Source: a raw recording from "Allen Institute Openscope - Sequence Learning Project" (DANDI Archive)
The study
Head-fixed mice on a running wheel passively watch three 2 s natural movie clips (A, B, C) while a multi-plane two-photon microscope images four visual cortical areas at two depths each. Sessions in random order come before and after training on the fixed sequence A-B-C, to ask whether cortical neurons come to predict a learned sequence.

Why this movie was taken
It is one recording of many, not chosen for what it shows, from a random-order session with no earlier training on record. Awake female mouse 677038, 92 days old, Cux2-CreERT2;Camk2a-tTA;Ai93 (GCaMP6f in upper-layer excitatory neurons; brighter when a cell fires); posteromedial visual cortex (PM), 173 µm deep, 43 min into the session. Left: fluorescence, fixed contrast. Right: same field as dF/F against each pixel's median in this clip, black 0% to white +44%; flickering speckle is noise. 142 frames over 59.26 s (about 0.42 s apart), each averaging 4 raw frames, motion-corrected, shrunk and smoothed, so brief or faint events may be blurred. Pixels 1.21 µm. Clips or grey screen change every 2 s (first changes: grey 0.8 s, B 2.8, A 4.8, grey 6.8, C 8.8). Recorded running speed is 0 until the last 3 s (mean 2 cm/s).

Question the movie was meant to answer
Which cells, if any, change in fluorescence during the clip, when, and is there any relation to the stimuli or running?

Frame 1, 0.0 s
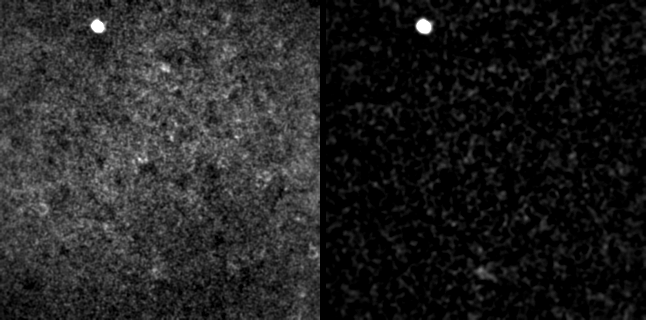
The system is a sheet of upper-layer excitatory neurons in PM, a higher visual area that receives input from primary visual cortex and other areas. When such a neuron fires, calcium enters through voltage-gated channels and binds GCaMP6f. The fluorescence rises quickly and typically decays over several hundred milliseconds, longer after a burst, so each signal is a smoothed trace of recent spiking. Firing here is usually sparse and can depend on visual input, locomotion and arousal. The experiment asks whether such cells come to predict a learned sequence; this untrained, random-order recording can show only which cells are active and whether they follow the clips.

At the start, one neuron is strongly active while almost all its neighbours are quiet. Its soma saturates the fluorescence view and also exceeds 44% above its own median, so this is more than constant bright labelling; it probably reflects a recent burst. Saturation hides whether its nucleus excludes the indicator, as it seems to in a few dim, ring-shaped cells elsewhere. A faint dF/F patch over a dim cell on the opposite side of the field may be weaker activity. The mouse is still, so running does not explain the bright cell, and one frame cannot link it to a stimulus.

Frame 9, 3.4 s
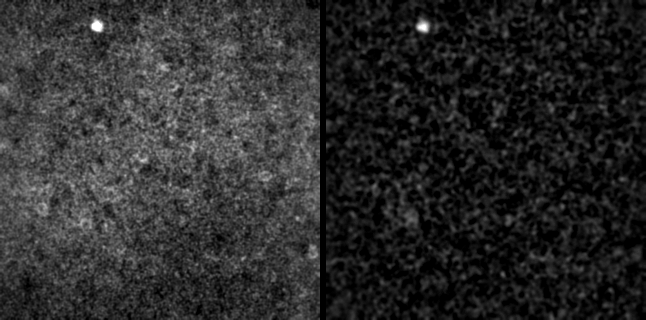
The bright neuron's calcium falls back over about 2 s and then starts to rise again. It stays above the dF/F ceiling at 0.4 s, shrinks through 1.3 and 1.7 s and is only faintly above its median at 2.1 and 2.9 s. This looks like GCaMP6f unbinding as calcium is pumped out after a burst; so slow a decline suggests a large calcium load or some firing that tapers off. The soma remains the brightest cell even near its median, so its resting signal is also high, from strong indicator expression or frequent firing.

By 3.4 s it is clearly brighter again, so it has probably fired anew. That is about 0.6 s after clip B replaced grey, and most of the decline spanned the grey period. A visual response is possible, but one pairing could be chance; running is excluded. The earlier faint patch is gone by 0.4 s. A ring-shaped cell in the opposite half now shows a weak rise, too near the noise to call.

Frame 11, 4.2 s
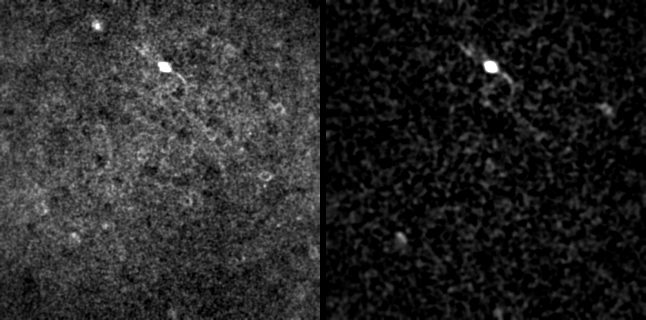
A second neuron now becomes strongly active. Its soma was only a dim spot at 3.4 s and barely brighter at 3.8 s, but by 4.2 s it saturates both views, and thin processes light up on either side. They are probably dendrites, where spikes travelling back from the soma could open voltage-gated calcium channels; one might be an axon. So large a rise in one frame, together with lit processes, suggests a burst.

The first neuron has fallen most of the way back by 3.8 s and dims further by 4.2 s, so its rise was brief. A small patch at 3.8 s is gone by the next frame, when two other cells show weak rises.

The ring-shaped cells keep their usual contrast and position at 4.2 s, so a shift in depth is unlikely to have produced the new signal. The neuron's activity comes about 1.4 s into clip B: a response to later content is possible, but one showing cannot establish it. The mouse remains still.

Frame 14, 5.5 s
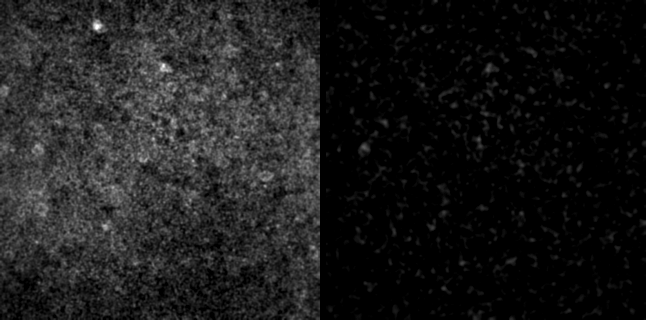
The second neuron appears to fire twice. Its signal falls and returns faster than one simple calcium decay: the soma drops to a little over half its displayed height at 4.6 s, exceeds the dF/F ceiling again at 5.0 s with one process faintly visible, and is near its median at 5.5 s. Two bursts with GCaMP6f losing calcium between them would do this. The ring-shaped cells do not sharpen and fade in step with it, so movement of the soma through the focal plane is a weaker explanation.

Other cells are raised only briefly: one at 4.6 s, then two others and, modestly, the first neuron at 5.0 s. One of those two is still barely raised at 5.5 s. The 5.0 s rises come about 0.2 s after clip A replaced B, so a visual response is possible, but this one transition cannot separate it from chance. The still mouse rules out running.

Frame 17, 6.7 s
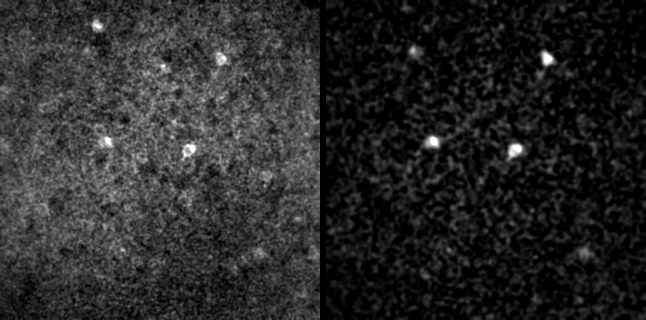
After a quiet spell through most of clip A, several PM neurons become active together, the first clear co-activation here. From 5.5 to 6.3 s no soma stands out, and the whole field is also dimmer than usual, which empties the dF/F view further. Then, within one frame, three separated somata that barely stood out exceed its ceiling, and two others rise weakly. Such jumps suggest short bursts; one soma keeps a darker centre, consistent with an indicator-excluding nucleus. The first neuron stays bright but near its median, so this is a different group.

Fluorescence also rises across the whole field, even over dark vessels and nuclei, so much of it is probably extra light, perhaps from the screen, with some neuropil activity possible. It cannot explain large rises in only a few cells, and the familiar rings stay in focus.

The mouse is still, so running is not the cause. This averaged frame spans the change from clip A to grey at 6.8 s, so the cells may share input from late clip A or respond to the change itself. A spontaneous or arousal-linked event remains open.

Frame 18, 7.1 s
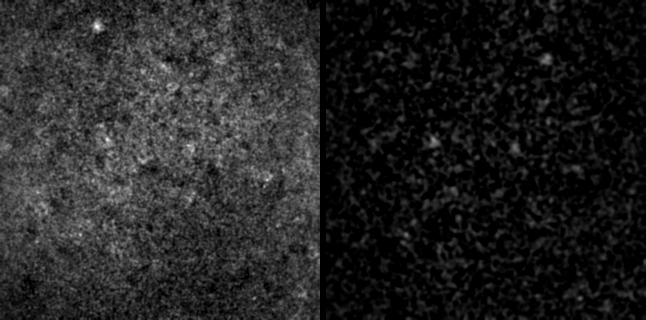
The co-active group falls silent almost as abruptly as it began. All three strong somata drop from above the dF/F ceiling to faint patches at the same sites, losing more than half of their signal in one frame, and the two weaker rises are lost in the noise. Spiking has probably stopped or become sparse, letting GCaMP6f release calcium as pumps clear it. So steep a fall in about 0.4 s fits short bursts with small calcium loads, unlike the first neuron's roughly 2 s decline; that neuron stays bright but near its median.

The faint field-wide rise also subsides, but much less than the somata, and the ring-shaped cells keep their usual contrast, so neither dimmer light nor a depth shift explains the drop. The lingering signal in all three cells also suits calcium decay.

Grey replaced clip A at 6.8 s, so these cells do not keep firing strongly through the grey. Brief drive from late clip A, a transient response to the switch, or a spontaneous event all remain possible. The mouse is still not running.

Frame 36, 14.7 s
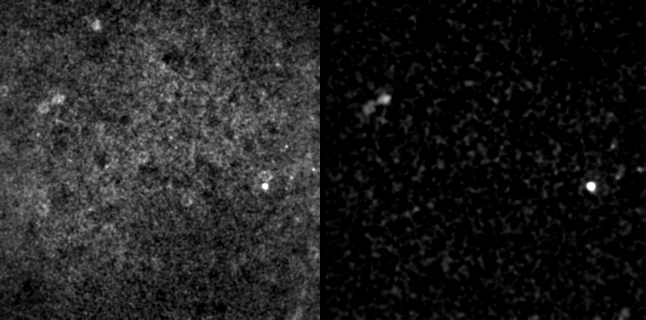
Activity in PM stays sparse and passes from one small set of neurons to another. The last co-active group is lost in the noise by about 7.6 s, when a different cell rises moderately, as does another at 8.8 s. At 9.2 s, about 0.4 s into clip C, a mid-field neuron nearly reaches the dF/F ceiling and a second, well-separated cell is moderately raised with a diffuse halo that may be nearby neuropil; a small spot and the first neuron rise modestly too. Both cells weaken at 9.7 s and the mid-field neuron is gone by 10.1 s. The field then stays nearly quiet until 13.0 s, when the same small spot brightens for two frames and the first neuron rises modestly again, about 0.2 s into the next clip C.

At 14.7 s, two adjacent somata are moderately active, while a compact structure beside a persistent ring-shaped cell exceeds the dF/F ceiling. It is smaller than the ring-shaped somata, so it may be an apical dendrite in cross-section or the edge of a soma. The ring-shaped cell itself barely changes.

This frame spans the 14.8 s switch, so late-stimulus drive or a response to the switch is possible, but spontaneous firing is equally open. Running is still zero.

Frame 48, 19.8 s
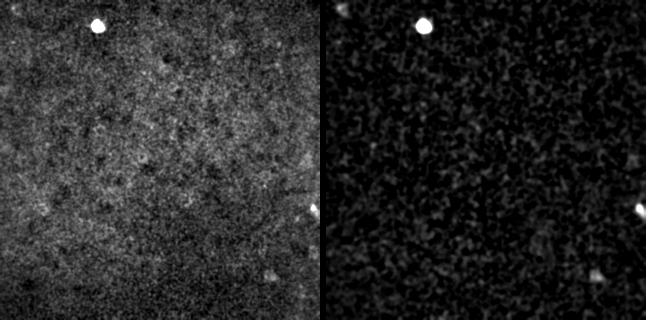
The first neuron bursts twice, after about 12 s with only small rises. At 16.8 s its soma saturates within one frame, a process joining it lights up, and a long winding strand some distance away brightens with it. The processes fade by 17.2 s and the soma is close to its median by 18.1 s. At 18.9 s soma, process and strand all light again, and the soma is still saturated at 19.8 s, so decay and continued firing cannot be told apart there. The process is probably a dendrite invaded by spikes; the strand, appearing with both bursts, may be another neurite of this cell.

Other neurons fire briefly. A soma on the opposite side of the field exceeds the dF/F ceiling at 15.1 s, a triangular, pyramidal-looking neuron does so at 15.6 s, and a ring-shaped neuron rises strongly at 17.7 s. The compact structure stays active through 15.6 s and is faint by 16.4 s, while the ring-shaped cell beside it barely changes, so it is probably not part of that cell. By 19.8 s a cell at the field's edge is strongly active and two others weakly.

Both bursts fall in the frame at the switch or just after it (16.8 and 18.8 s), suggestive but unproven; the neuron did not burst at most earlier switches. The mouse remains still.

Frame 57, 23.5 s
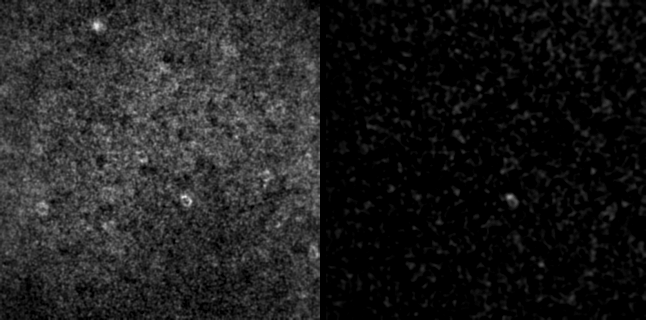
The first neuron stops firing strongly and clears its calcium. Its soma is still above the dF/F ceiling at 20.2 s and falls through 21.0 s, but the decline halts at 21.4 s, soon after the 20.8 s switch, before resuming; the soma is modest at 21.9 s and near its median only by about 23 s. Some added spikes could explain the pause. The whole decline is much slower than the one after its 16.8 s burst, which took little more than 1 s, so tapering firing is a better explanation than a fixed slow clearance. The soma shows no clear new rise at 23.5 s, after the 22.8 s switch, which weakens the idea that it responds to every switch.

The strongly active cell at the field's edge drops steeply by 20.2 s, just as a corner cell, faint at 19.8 s, exceeds the dF/F ceiling; that cell fades over the next second or so. A ring-shaped neuron rises moderately at 21.0 s and again at 23.5 s, both soon after switches, and another neuron rises at 21.4 s. Focus is unchanged, so brief firing is likely. Small points at 21.9 s may be dendrites or boutons, but they do not persist. Running remains zero.

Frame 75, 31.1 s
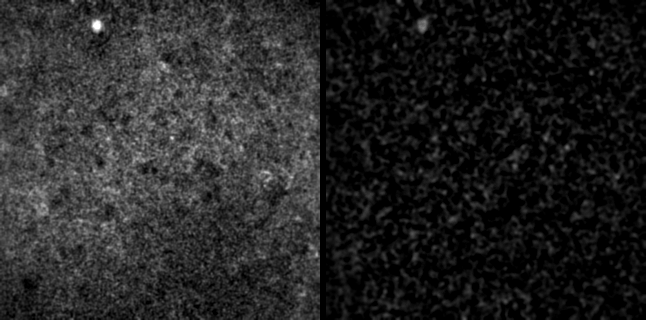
PM neurons fire one after another, with two strong bursts in quick succession. At 25.6 s one soma is strongly but briefly raised. By 26.1 s, about 1.3 s into clip A, a triangular, pyramidal-looking soma exceeds the dF/F ceiling with short processes radiating from it, probably dendrites carrying spike-evoked calcium. It stays above the ceiling at 26.5 s, is moderate at 26.9 s and is gone by 27.3 s.

The first neuron starts to brighten at 26.5 s and saturates at 26.9 s, with its process and the winding strand lit again, so the strand is more likely its own neurite. It falls by 28.6 s, rises afresh to the ceiling at 29.0-29.4 s, and rises modestly once more at 31.1 s after nearly settling. These are probably further short bouts of firing.

The compact structure beside the persistent ring-shaped cell exceeds the ceiling from 27.3 s, with two other cells moderately raised, and stays bright at 28.6 s before fading, again while its neighbour barely changes. That supports its being a separate neurite or cell.

The first neuron's rise at 26.5 s comes before or just at the 26.8 s switch, though its later ones follow switches by 0.2-0.3 s. Shared visual drive and spontaneous activity both remain possible. Running remains zero.

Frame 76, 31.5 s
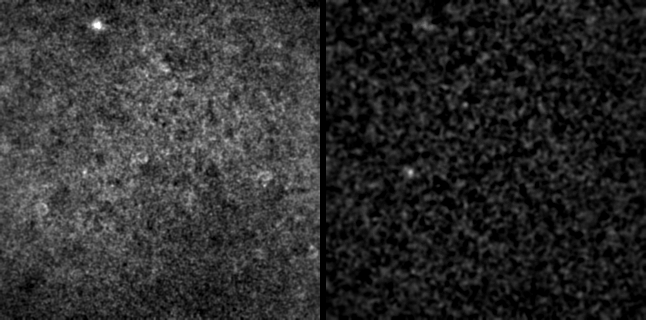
The PM population stays nearly silent, and the first neuron's small calcium rise begins to subside. Its soma was modestly raised at 31.1 s and is little lower by 31.5 s once the brighter background is allowed for; only a faint patch remains in dF/F, although it is still the brightest cell. The ring-shaped cells have not changed focus between these frames, so the rise at 31.1 s probably reflects a few spikes rather than a shift in depth.

The whole field brightens at 31.5 s, about as much over dark vessels and nuclei as over cell bodies. Neuropil activity should be weaker there, so extra light, perhaps from the screen, is more likely.

A compact structure elsewhere brightens moderately and stands out in both views. It is smaller than the ring-shaped somata, so it may be a dendrite in cross-section or the edge of a cell, carrying a brief calcium rise. It appears about 0.7 s after the 30.8 s switch, but no group of somata joins it, so there is no sign of a shared response of cells to that switch. The mouse remains still.

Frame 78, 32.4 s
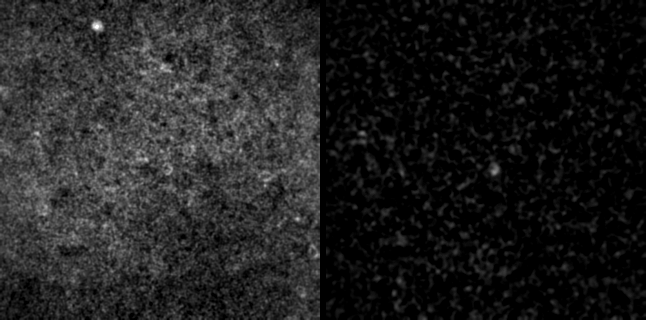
One ring-shaped neuron becomes modestly active while the rest of the PM population stays quiet. By 32.4 s its rim is raised in dF/F around a darker centre and stands out in fluorescence too, as expected of a soma whose nucleus excludes GCaMP6f. It did not stand out at 31.5 or 31.9 s, so a few spikes may have just let calcium in. The field as a whole dims at 32.4 s, so the rise is not part of a general brightening, and the familiar rings keep their contrast, so refocusing is unlikely. The rise is small and seen in one frame, so firing is only probable.

The compact structure is already weaker at 31.9 s and lost in the noise by 32.4 s, which fits a small, quickly cleared calcium rise. The first neuron is back close to its median.

The ring-shaped cell's rise comes about 1.6 s after the 30.8 s switch, so it is not an onset response; late-stimulus drive or spontaneous firing remains possible. Running is still zero.

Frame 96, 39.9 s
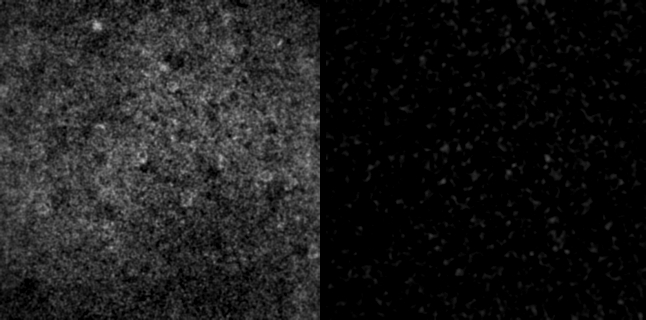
PM firing stays sparse: a pair of nearby neurons is active together, then one neuron near the middle of the field. The pair, about 25 µm apart, lights up at 36.6 s, one strongly and one moderately, and both have nearly faded by 37.4 s. The frame falls late in clip B and spans the 36.8 s switch. The mid-field soma does not stand out at 38.3 s, is bright in both views at 38.7 s, and is already lost in the noise at 39.1 s, so its burst was short. It occupies the same site as the neuron active at 9.2 s. This frame spans the 38.8 s switch to clip C, so late-stimulus drive, an onset response and spontaneous firing are all possible. Weaker rises at 38.7 and 39.5 s near the margin are also brief.

The modestly active ring-shaped neuron is back at baseline by 33.6 s, when another cell rises weakly. From 35.3 to 36.1 s the whole field brightens during clip B, equally over vessels, nuclei and cell bodies; light from the screen is a likelier cause than neuropil activity.

The first neuron shows no new burst and is slightly dimmer than before at 39.5-39.9 s, perhaps because its firing has dropped. The mouse remains still.

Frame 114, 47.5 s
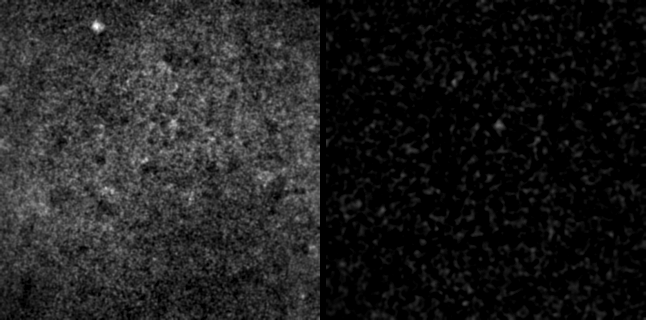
PM firing remains sparse, with brief activity moving from one neuron to a small group and then fading. At 41.2 s a cell beside the persistent ring-shaped neuron lights up, exceeds the dF/F ceiling at 41.6 s and is almost gone by 42.0 s, consistent with a short burst. Its bright rim and darker centre show a soma with a GCaMP6f-excluding nucleus. It is not the compact structure active at 14.7 and 27.3 s: its centre lies about 12 µm away and that site stays dark. The rise follows the switch to grey by about 0.4 s. The triangular neuron seen at 15.6 s rises moderately at 42.0 s.

At 45.0 s, about 0.2 s after another switch, two adjacent somata rise moderately with a distant small bright spot, at the site of the spot seen at 13.0 s. The somata fade at once, but the spot is brighter at 45.4 s and gone by 46.2 s; it may be a dendrite or the top of a cell. Shared drive or coincidence could explain the grouping.

The first neuron regains its usual brightness and rises modestly once at 46.2 s, 1.4 s into clip C. The mid-field neuron of 38.7 s is weakly raised at 47.1 s and fainter at 47.5 s, too near the noise to be certain. The mouse remains still.

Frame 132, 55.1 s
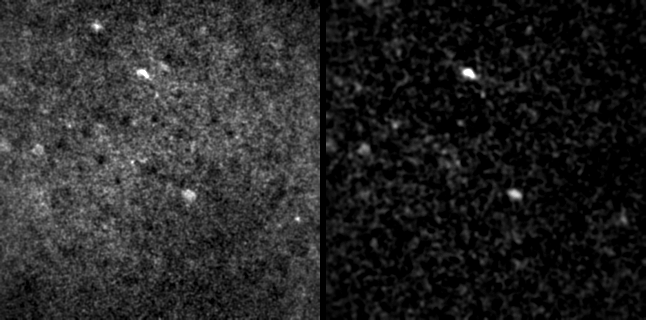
One neuron fires in repeated episodes while several others are active briefly. The neuron brightens at one edge of its ring at 48.8 s, is stronger at 49.2 s and is at baseline by 50.0 s. It rises again at 52.5 s and stays raised through 55.1 s, peaking at 54.2 s. Because the signal strengthens again after weakening at 53.4 s, renewed spiking is likelier than a single slow decay. The rise is already present just before the 52.8 s switch, so that switch cannot have started it.

The pyramidal-looking neuron that burst at 26.1 s shows a weak ring at 48.3 s. A cell at the field's margin is strongly raised only at 50.4 s, one member of the 6.7 s trio rises moderately at 52.1 s, and another soma at 54.2 s, fading by 55.1 s.

At 55.1 s, about 0.3 s into clip A, an elongated structure, probably a soma, exceeds the dF/F ceiling with a small spot nearby, perhaps its process, and a few other cells rise weakly. Focus and position of the familiar cells are unchanged, so a short burst is the simplest reading. Recorded running has not begun.

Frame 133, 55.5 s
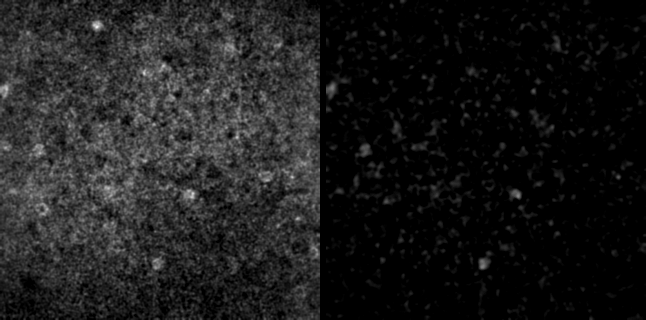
Most of the activity at 55.1 s ends within one frame. The elongated structure drops from above the dF/F ceiling to the noise or near it, while its small companion spot vanishes. The familiar ring-shaped neurons look the same in both frames, so this is more likely a short burst with GCaMP6f quickly releasing its calcium than a profile slipping out of focus. The field-wide signal falls too, but equally over vessels, nuclei and cell bodies, as a change in stray light would do; clip A is by now about 0.7 s old.

The repeatedly active neuron remains raised, though weaker, and a ring-shaped cell near one edge stays weakly raised, consistent with residual calcium or low-rate firing. The cell at the margin that lit up at 50.4 s is moderately raised again. Another neuron, well separated from these, now rises modestly about 0.7 s after the 54.8 s switch; it is the stronger of the pair active at 36.6 s, so a few spikes are plausible. The first neuron rests near its median. Recorded running has still not begun.

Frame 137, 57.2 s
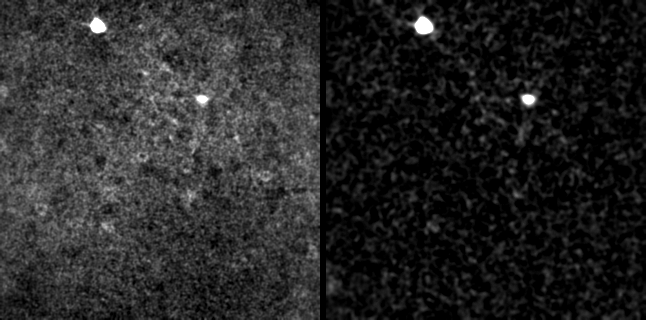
PM firing now passes quickly through three neurons. A triangular, pyramidal-looking neuron fires first, the same cell that burst at 26.1 s: at 55.9 s its soma exceeds the dF/F ceiling and several dendrites light up, probably carrying back-propagating spikes. Most of the dendrites fade by 56.3 s, the soma shrinks at 56.7 s and is near its median by 57.2 s. Thin processes, with more membrane per volume, would be expected to clear calcium sooner. Both of this cell's strong bursts begin about 1.1-1.3 s into clip A, but other showings of A did not drive it.

The first neuron rises slightly at 56.3 s, bursts at 56.7 s with bright dendrites, and stays saturated at 57.2 s as they fade. The separate strand lights up with it, as in its bursts at 16.8, 18.9 and 26.9 s, so it is probably this cell's neurite. A compact, soma-like structure joins at 57.2 s, at the site of the small spot seen at 45.4 s.

The recorded running average is zero up to 57 s and nonzero only after it, so the first two bursts precede detectable running and only the compact cell's could accompany it. The first neuron's early rise also precedes the 56.8 s switch. The slight field-wide brightening at 57.2 s needs no change of focus, since familiar cells stay sharp.

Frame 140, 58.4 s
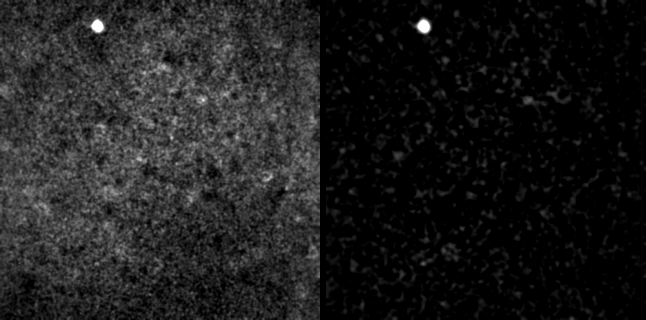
PM firing winds down although the wheel record shows the mouse running slowly, so locomotion does not bring a sustained rise in activity here. The compact cell's signal shrinks at 57.6 s, is moderate by 58.0 s and is only a faint patch by 58.4 s. This graded fall over about 1.2 s fits GCaMP6f releasing calcium after a short burst. The first neuron clears more slowly: its dendrites are already lost by 57.6 s, but its soma is still above the dF/F ceiling at 58.4 s, smaller than before. This resembles some of its earlier slow declines at rest, so running need not explain it.

A corner cell is weakly raised at 57.6 s and a ring-shaped neuron modestly at 58.0 s, each gone by the next frame; the second is at the site of the ring that rose at 32.4 s. Focus does not change, so brief low-rate firing is plausible. The field-wide signal fades through clip C, as it does in most showings of that clip while the mouse is still, so it is not evidence of a running effect. No switch falls within this interval.

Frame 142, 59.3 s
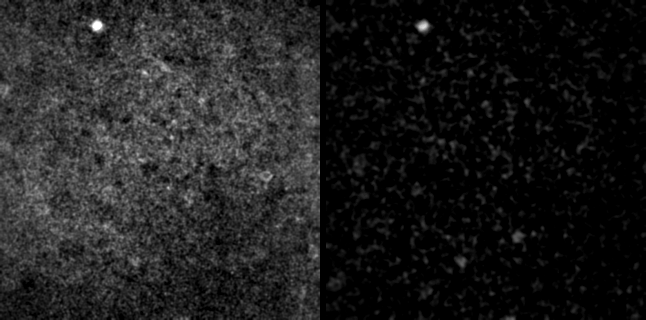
The PM population ends the clip nearly silent, with the first neuron still clearing calcium from its last burst. Its soma is above the dF/F ceiling at 58.4 s, smaller at 58.8 s and only moderately raised by 59.3 s, about 2.5 s after the burst appeared. The decline continues through the 58.8 s switch without a new rise, resembling its slow declines at rest. The compact cell shrinks to a small point at 58.8 s and is then lost in the noise.

Two separated patches rise weakly at 59.3 s, about 0.5 s after the switch. They could be somata firing a few spikes, but they are close to the noise and appear in only the last frame.

Across the clip, individual neurons and small groups fire briefly, and the first neuron bursts repeatedly. No cell follows the switches consistently, although the first neuron's rises tend to come soon after one. About 2 s of slow running is too little to establish or exclude a locomotion effect.

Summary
Upper-layer excitatory neurons in PM combine visual input with local and arousal-related signals. Spikes admit calcium, GCaMP6f brightens, and fluorescence falls as calcium is cleared.

Activity here was sparse and brief. One neuron, bright even at rest, was strongly active at 0 s, burst at 16.8, 18.9, 26.9 and 56.7 s, and had smaller rises at 3.4, 5.0, 9.2, 29.0-29.4, 31.1 and 46.2 s. A second neuron probably burst twice at 4.2-5.0 s. Three separated somata rose together at 6.7 s and were nearly silent by 7.1 s. One pyramidal-looking neuron burst at 26.1 and 55.9 s. Others included a compact structure at 14.7 and 27.3 s, a separate soma beside it at 41.2-41.6 s, a mid-field cell at 9.2 and 38.7 s, a nearby pair at 36.6 s, a repeatedly active cell at 48.8-49.2 and 52.5-55.1 s, and a compact cell at 57.2 s. The familiar cells kept their position and focus throughout, so depth motion explains little of this.

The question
The movie answers this partly. It clearly shows which cells change and when, as listed above.

No cell follows the stimuli consistently. About seven of the first neuron's ten rises begin within 0.6 s after a switch, where about three would be expected by chance, but they follow different stimuli, it is quiet at most switches, and its rises at 26.5 and 56.3 s begin before one. The pyramidal-looking neuron's two bursts both come 1.1-1.3 s into clip A, yet four other showings of A fail to drive it. The trio's frame spans the change from clip A to grey.

Fluorescence of the whole field does follow the clips: it rises over the first second of B, peaks early and then falls in C, and falls through most of A. Reliable neuropil responses are known in mouse V1 [PMC5519560]. Here, however, the change is nearly equal over vessels, nuclei, dim neuropil and bright cells, so stray screen light is the likelier source; it should not be counted as a PM response.

Running cannot explain activity in the first 57 s, when recorded speed averages zero. The pyramidal and first-neuron bursts at 55.9 and 56.7 s precede it, and activity then falls. A locomotion effect is neither established nor excluded, and prediction cannot be judged.

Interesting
1. The first neuron is bright at rest and often clears slowly, but not always: it fell most of the way in little over 1 s after its 16.8 s burst and took about 2-3 s after others. Since the same cell does both, continued or tapering firing is likelier than a fixed delay from calcium buffering by GCaMP6f. Saturated peaks limit this. Unsaturated traces and targeted electrical recording would test it.

2. Three separated somata rise and fall together at 6.7-7.1 s. They may share input or form a local ensemble. The co-activity is clear, but it was seen once, and one member was later active without the other two (52.1 s). Testing whether they co-fire across the session beyond shuffled controls, with pupil size accounted for, would help.

3. Dendrites light up with somata and fade first (16.8-17.2 and 55.9-57.2 s), and one strand lights with all four of the first neuron's bursts whose onset is seen. This suggests back-propagating spikes and faster clearance in thin processes, and the strand is probably this cell's neurite. Tracing the cell in a depth stack and faster imaging of soma and strand would test it.

